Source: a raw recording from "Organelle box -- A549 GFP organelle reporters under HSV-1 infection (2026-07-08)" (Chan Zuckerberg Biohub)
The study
Live A549 human lung adenocarcinoma cells, each well carrying one GFP-tagged organelle marker, were left uninfected or infected with mCherry-tagged herpes simplex virus 1 (HSV-1) at MOI 3 and filmed on a spinning-disk confocal. The collection lets organelles, cell shape and nuclei be compared with and without virus. With this marker there are 18 uninfected fields (wells A4, D4) and 32 infected fields (wells B4, C4); fields of one well may overlap and are not independent replicates.

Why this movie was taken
It is one uninfected control field, not chosen for what it shows, so it may be uneventful. Top left: GFP-PEX3 (peroxisomes), a maximum projection that may not span the cells' whole depth. Top right: label-free phase, one plane. Bottom left: the virus's mCherry channel, one plane; no virus was added here. Bottom right: Hoechst (DNA), one plane. Seven frames, at 0, 3, 6, 9, 12, 15 and 18 h after virus was added to the infected wells; 0.351 µm per pixel. Cells can move, divide or detach unseen between frames. Fluorescence is shown at fixed contrast with gamma 0.7, and the brightest parts can saturate. Bleaching, drift and focus are not corrected.

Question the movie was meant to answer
Without virus, do peroxisome distribution, cell shape and number, nuclei and the mCherry channel change over 18 h, and if so, how?

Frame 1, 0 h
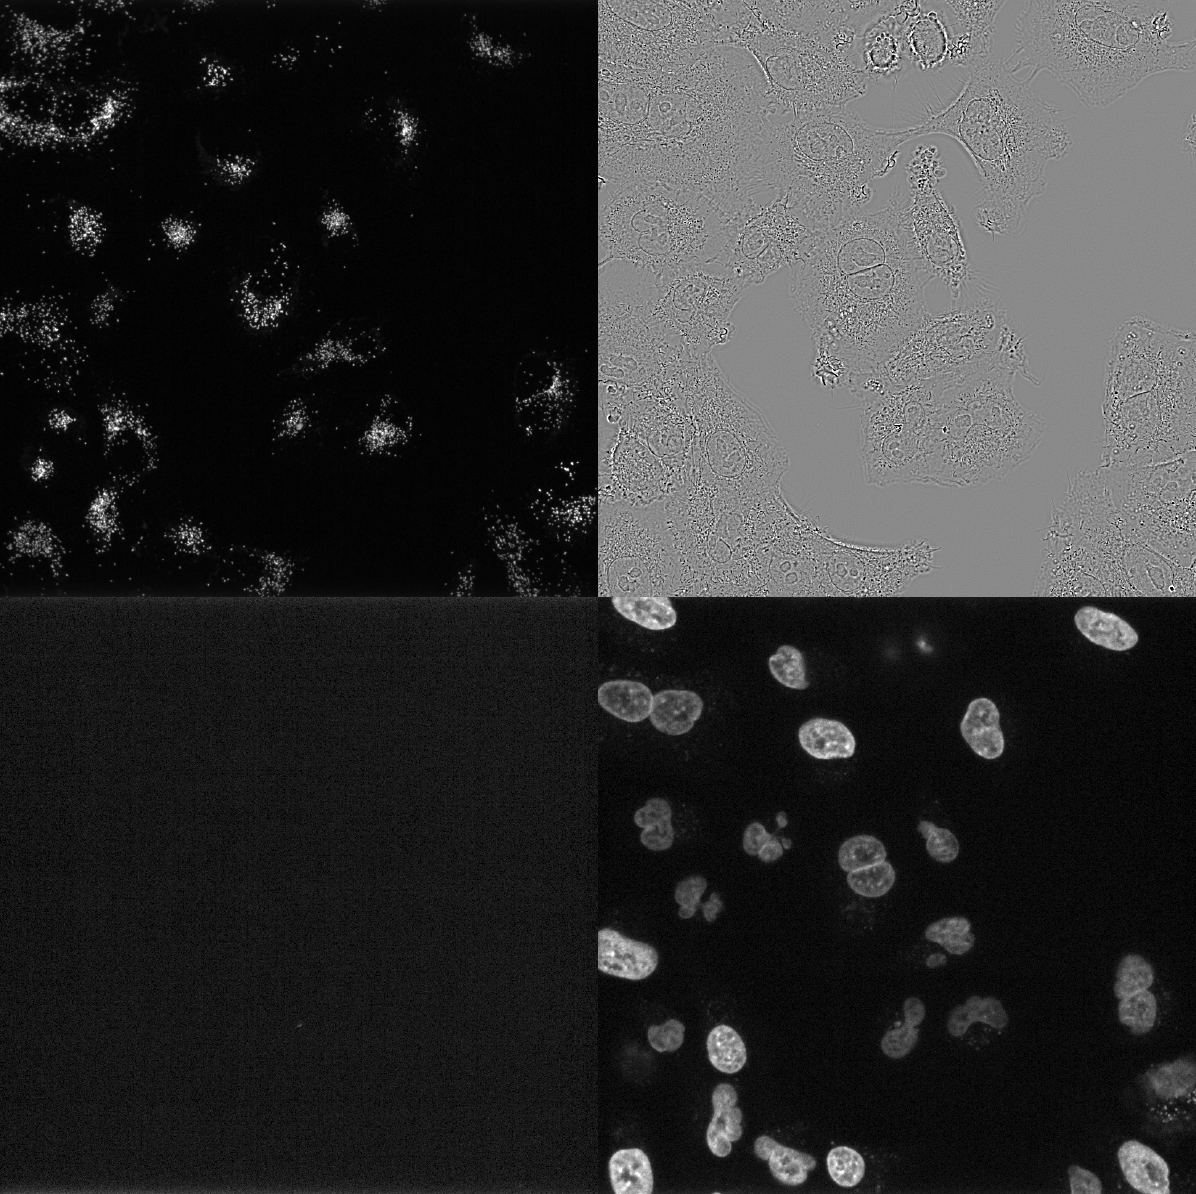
These are A549 lung carcinoma cells, an adherent epithelial line that spreads, crawls and divides on the substrate. GFP-PEX3 sits in the peroxisome membrane, where PEX3 helps insert other membrane proteins. Peroxisomes oxidise fatty acids, break down peroxide and support antiviral signalling, and in mammalian cells kinesin and dynein move them along microtubules [PMC5888202]. This uninfected field tests what these features do over 18 h without HSV-1, so that drift in culture is not mistaken for infection.

The cells start subconfluent and mostly well spread, with broad lamellae bordering open substrate that fills about a quarter of the field. Their peroxisomes are separate puncta gathered beside or around the nucleus. One cluster fills the hollow of a bean-shaped nucleus, probably around the centrosome, where microtubules converge.

The nuclei are already far from uniform. Some are smooth ovals, but many are lobed, paired or accompanied by small DNA bodies resembling micronuclei. Since no virus is present, these shapes belong to the baseline; failed cytokinesis or faulty chromosome segregation is a likely source, though earlier handling or Hoechst stress could contribute. Two rounded bodies near the upper edge stand side by side about 17 µm apart, each with a few peroxisomes and faint DNA blurred by lying above the focal plane; they could be a newly divided pair or detaching cells.

The mCherry channel shows no cell-shaped signal, as expected without virus. One refractile granule beside a lobed nucleus glows in the mCherry, GFP and Hoechst channels alike, so it is autofluorescent.

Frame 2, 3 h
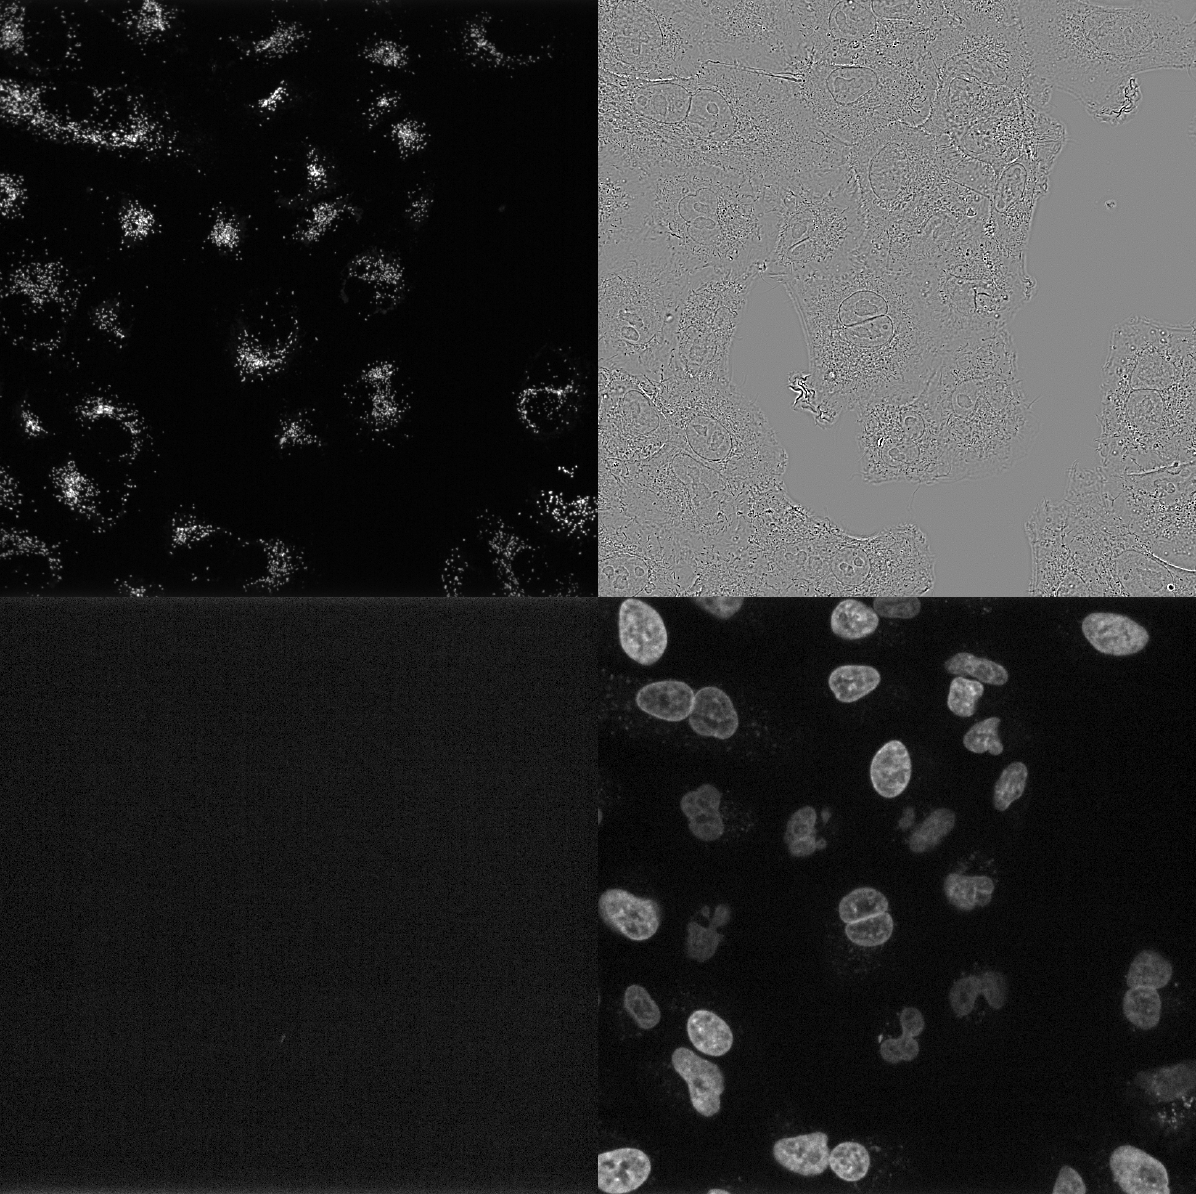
The cells are closing ranks and dividing. Those on the crowded side crawl toward the open substrate and spread, probably by Rac- and actin-driven lamellipodia. The binucleate cell near the upper edge and several lobed-nucleus neighbours advance together, while cells across the gap barely move, so this is migration rather than stage drift. The upper group now forms a continuous sheet, and the narrow spindle-shaped cell is no longer distinct.

Four small, mostly angular nuclei now stand at the front of that sheet, where one large bilobed nucleus and the two rounded bodies had been. The lower two each hold a little under half of the lost bilobed nucleus's area-summed Hoechst signal and each has its own peroxisome cluster, so that cell probably divided unseen. The upper two lie touching and have flattened out, as expected if the rounded bodies were new daughters that respread, though loss of those bodies and entry from outside remain possible.

The central binucleate cell and many lobed nuclei persist, so these shapes are stable rather than an immediate prelude to death. Peroxisomes remain separate perinuclear puncta, moving with their cells and nuclei. The mCherry channel still shows no cell-shaped signal.

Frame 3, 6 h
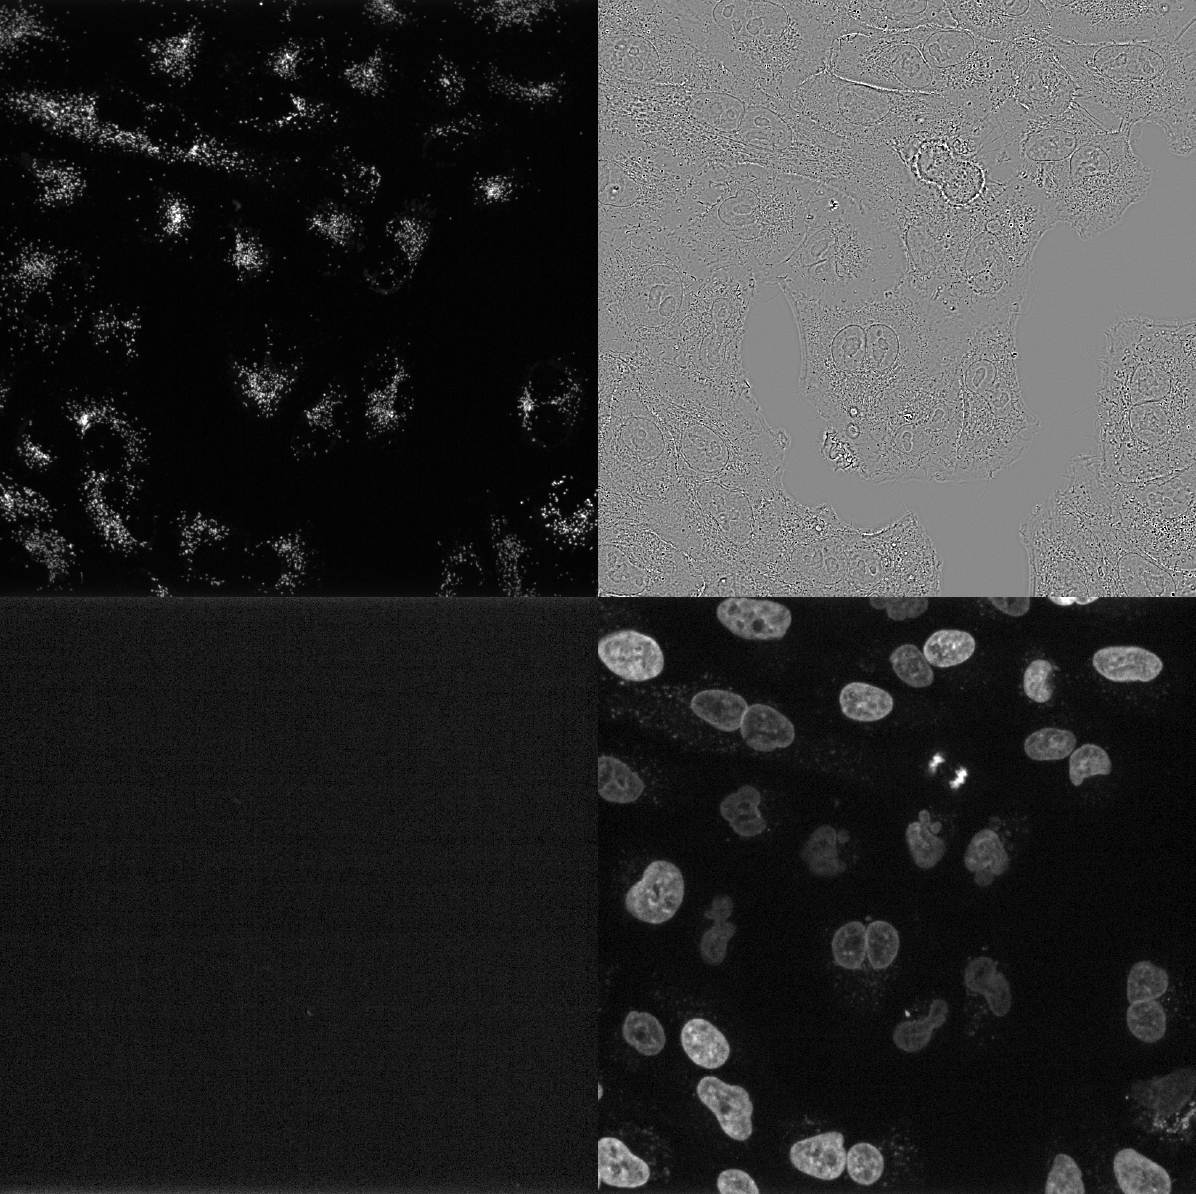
A cell within the upper sheet is dividing: its condensed chromosomes have separated into two compact masses about 10 µm apart, and the rounded cell is pinched between them, so it is in late anaphase or telophase with cytokinesis under way. The mother was probably the smooth oval nucleus seen nearby at 3 h, allowing for the sheet's advance. Its sparse peroxisomes lie scattered rather than in one juxtanuclear cluster, probably because the spindle has replaced the interphase microtubule array. In HeLa cells peroxisomes gather at the spindle poles and are shared equally [PMC2633614]; here more puncta lie in one half than in the other, so equal sharing is not evident in this cell. The division shows that the culture is cycling and that rounding alone is not damage.

The upper cells keep moving into open substrate, and the central group has joined up and narrowed the gap. The central binucleate cell's paired nuclei have turned roughly a quarter turn while its peroxisomes stay on the same side, suggesting motor-driven nuclear rotation. Lobed nuclei change outline but persist. Peroxisomes elsewhere remain punctate, and the mCherry channel shows no cell-shaped signal.

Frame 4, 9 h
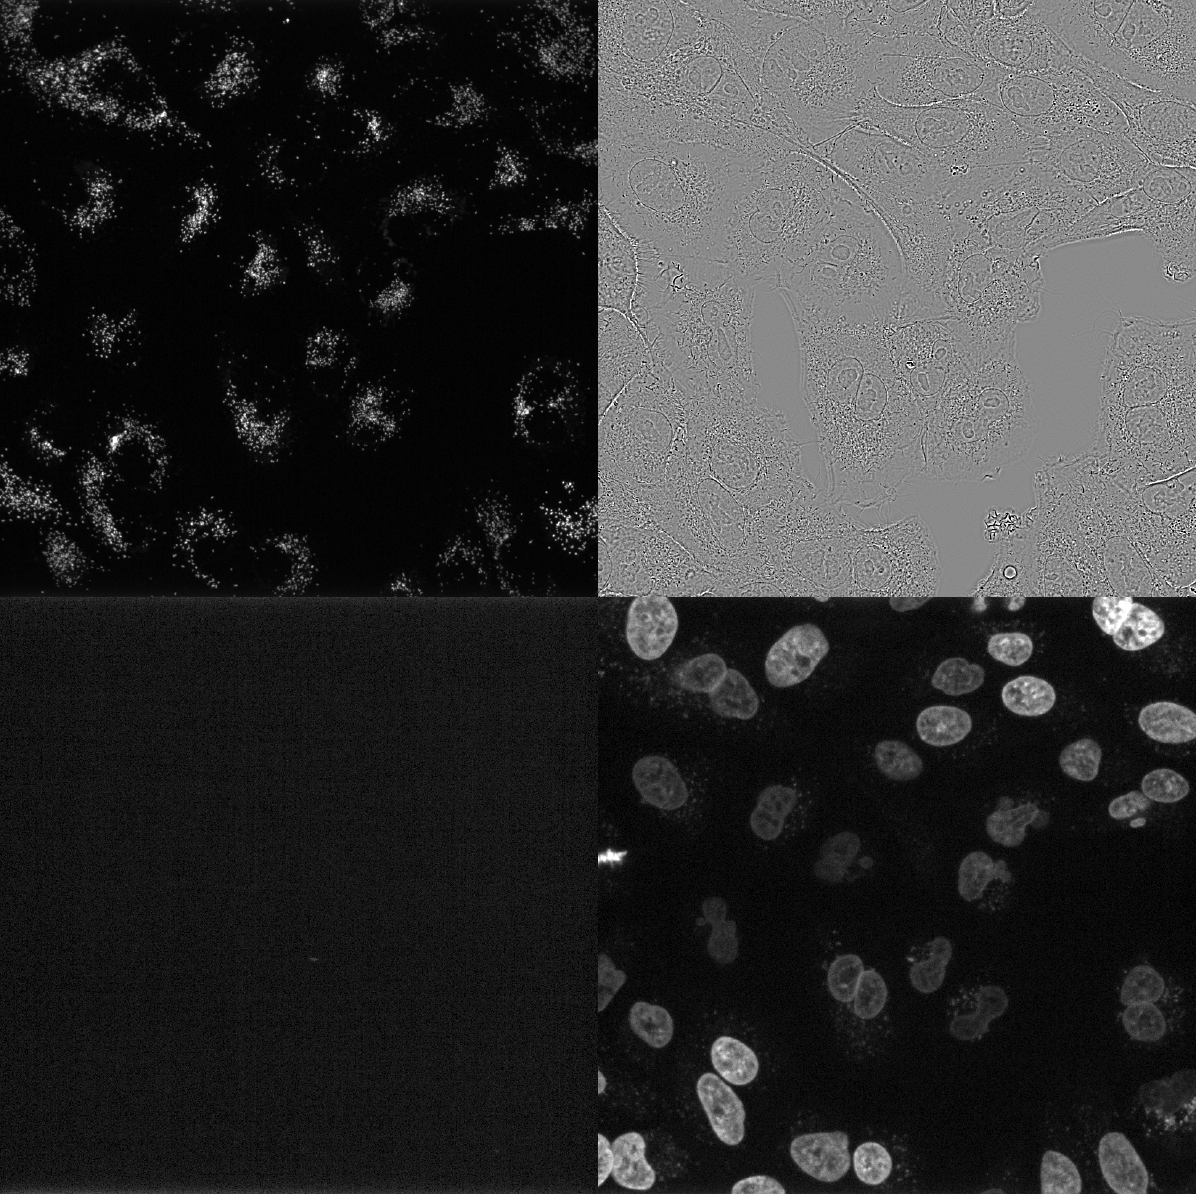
The culture keeps cycling. The pinched telophase cell has finished or left that stage: no condensed chromosomes or rounded outline remain there, so its daughters probably decondensed their DNA and respread. A dim nucleus with sparse peroxisomes nearby is only a weak candidate daughter, since it holds about a quarter of the presumed mother's Hoechst signal, and crowding prevents a firm match. Another cell has entered mitosis at the left edge, with intensely compact chromatin resembling a metaphase plate and sparse peroxisomes around it; the large bean-shaped nucleus just inside that edge at 6 h is gone and probably belonged to this cell.

The elongated binucleate cell in the upper sheet has stopped advancing and drawn back. Its peroxisomes, strung along roughly 85 µm at 6 h, now fill a shorter, wedge-shaped patch around its nuclei. The end that had been leading withdrew by about 16 µm and the nuclei moved back by a similar distance, so its front extension probably retracted and carried the microtubule array with it. In the central group, a lobed nucleus has slid roughly 22 µm past its neighbour, its sparse peroxisomes travelling with it. Lobed and paired nuclei persist, gaps narrow further, and mCherry still shows no cell-shaped signal.

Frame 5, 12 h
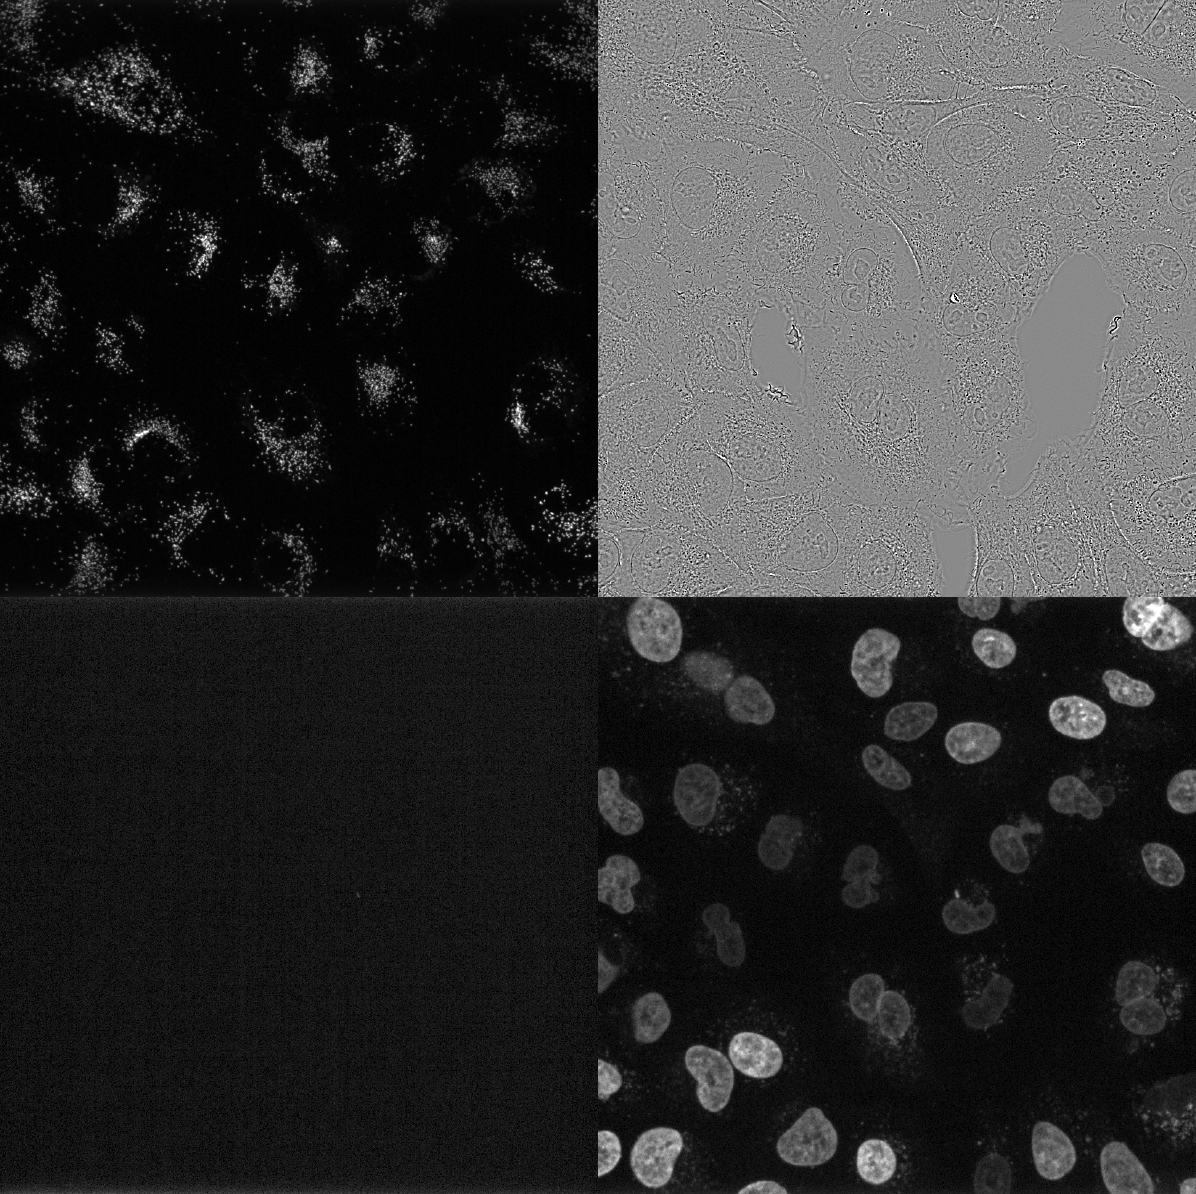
The cell in metaphase at the left edge has probably divided: its compact plate is gone, and two matching indented nuclei now flank that site about 28 µm apart, each with its own peroxisome cluster and a similar Hoechst signal. Both daughters apparently inherited peroxisomes and regathered them after interphase microtubules reformed. Their notched outlines suggest lobing can arise at mitotic exit, although the presumed mother's nucleus was already bean-shaped.

The monolayer is also sealing. Lamellae have shortened the left slit and bridged the larger gap, splitting it in two, so open substrate has halved since 9 h to under 5% of the field. Three lobed-nucleus cells beside that gap have moved roughly 16 to 23 µm as a file, with their peroxisomes on the leading side of the nucleus. The neighbour behind hardly moved, but its peroxisomes gathered on the side facing the file, perhaps as its centrosome repolarised.

The binucleate cells persist. The mCherry speck carried by the rearmost cell of this file is the refractile granule that also glows in GFP and Hoechst, so it is autofluorescence rather than viral expression.

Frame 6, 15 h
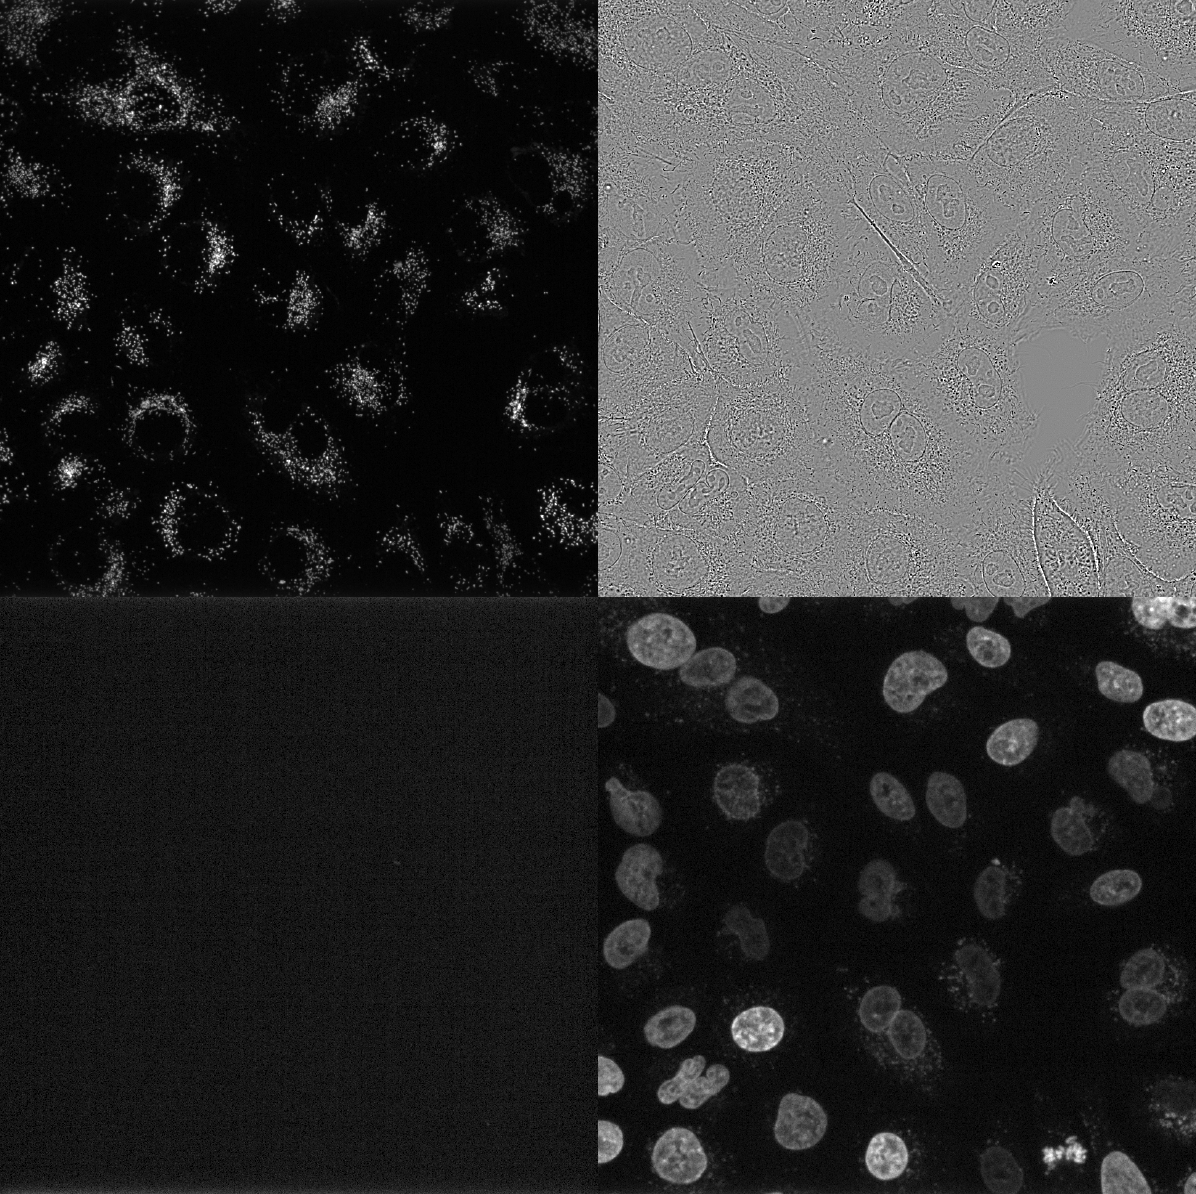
The culture is still dividing. Near the left edge, two deeply lobed nuclei now lie side by side, with separate peroxisome clusters on their outer sides, where one bean-shaped nucleus stood at 12 h; together they hold about the same Hoechst signal as that nucleus. The cell probably divided unseen and its daughters are in early G1, strengthening the idea that lobing can arise at mitotic exit, although fragmentation of a single nucleus is possible. At the lower edge, a cell has drawn in its margins and condensed its chromosomes into irregular clumps, probably in prometaphase; disordered anaphase is an alternative.

Cells are also sealing the sheet: the left slit has closed, and the main gap has shrunk as a cell crawled about 19 µm into its upper end. The lobed-nucleus file advanced a further 13 to 22 µm. Peroxisomes in these migrating cells still cluster ahead of the nucleus, perhaps marking a forward centrosome, as in migrating fibroblasts whose centrosome lies between nucleus and leading edge [PMC3555813]. In the neighbour behind, the nucleus has moved into its peroxisome cap, leaving puncta on both sides.

The mCherry channel shows only the travelling autofluorescent granule.

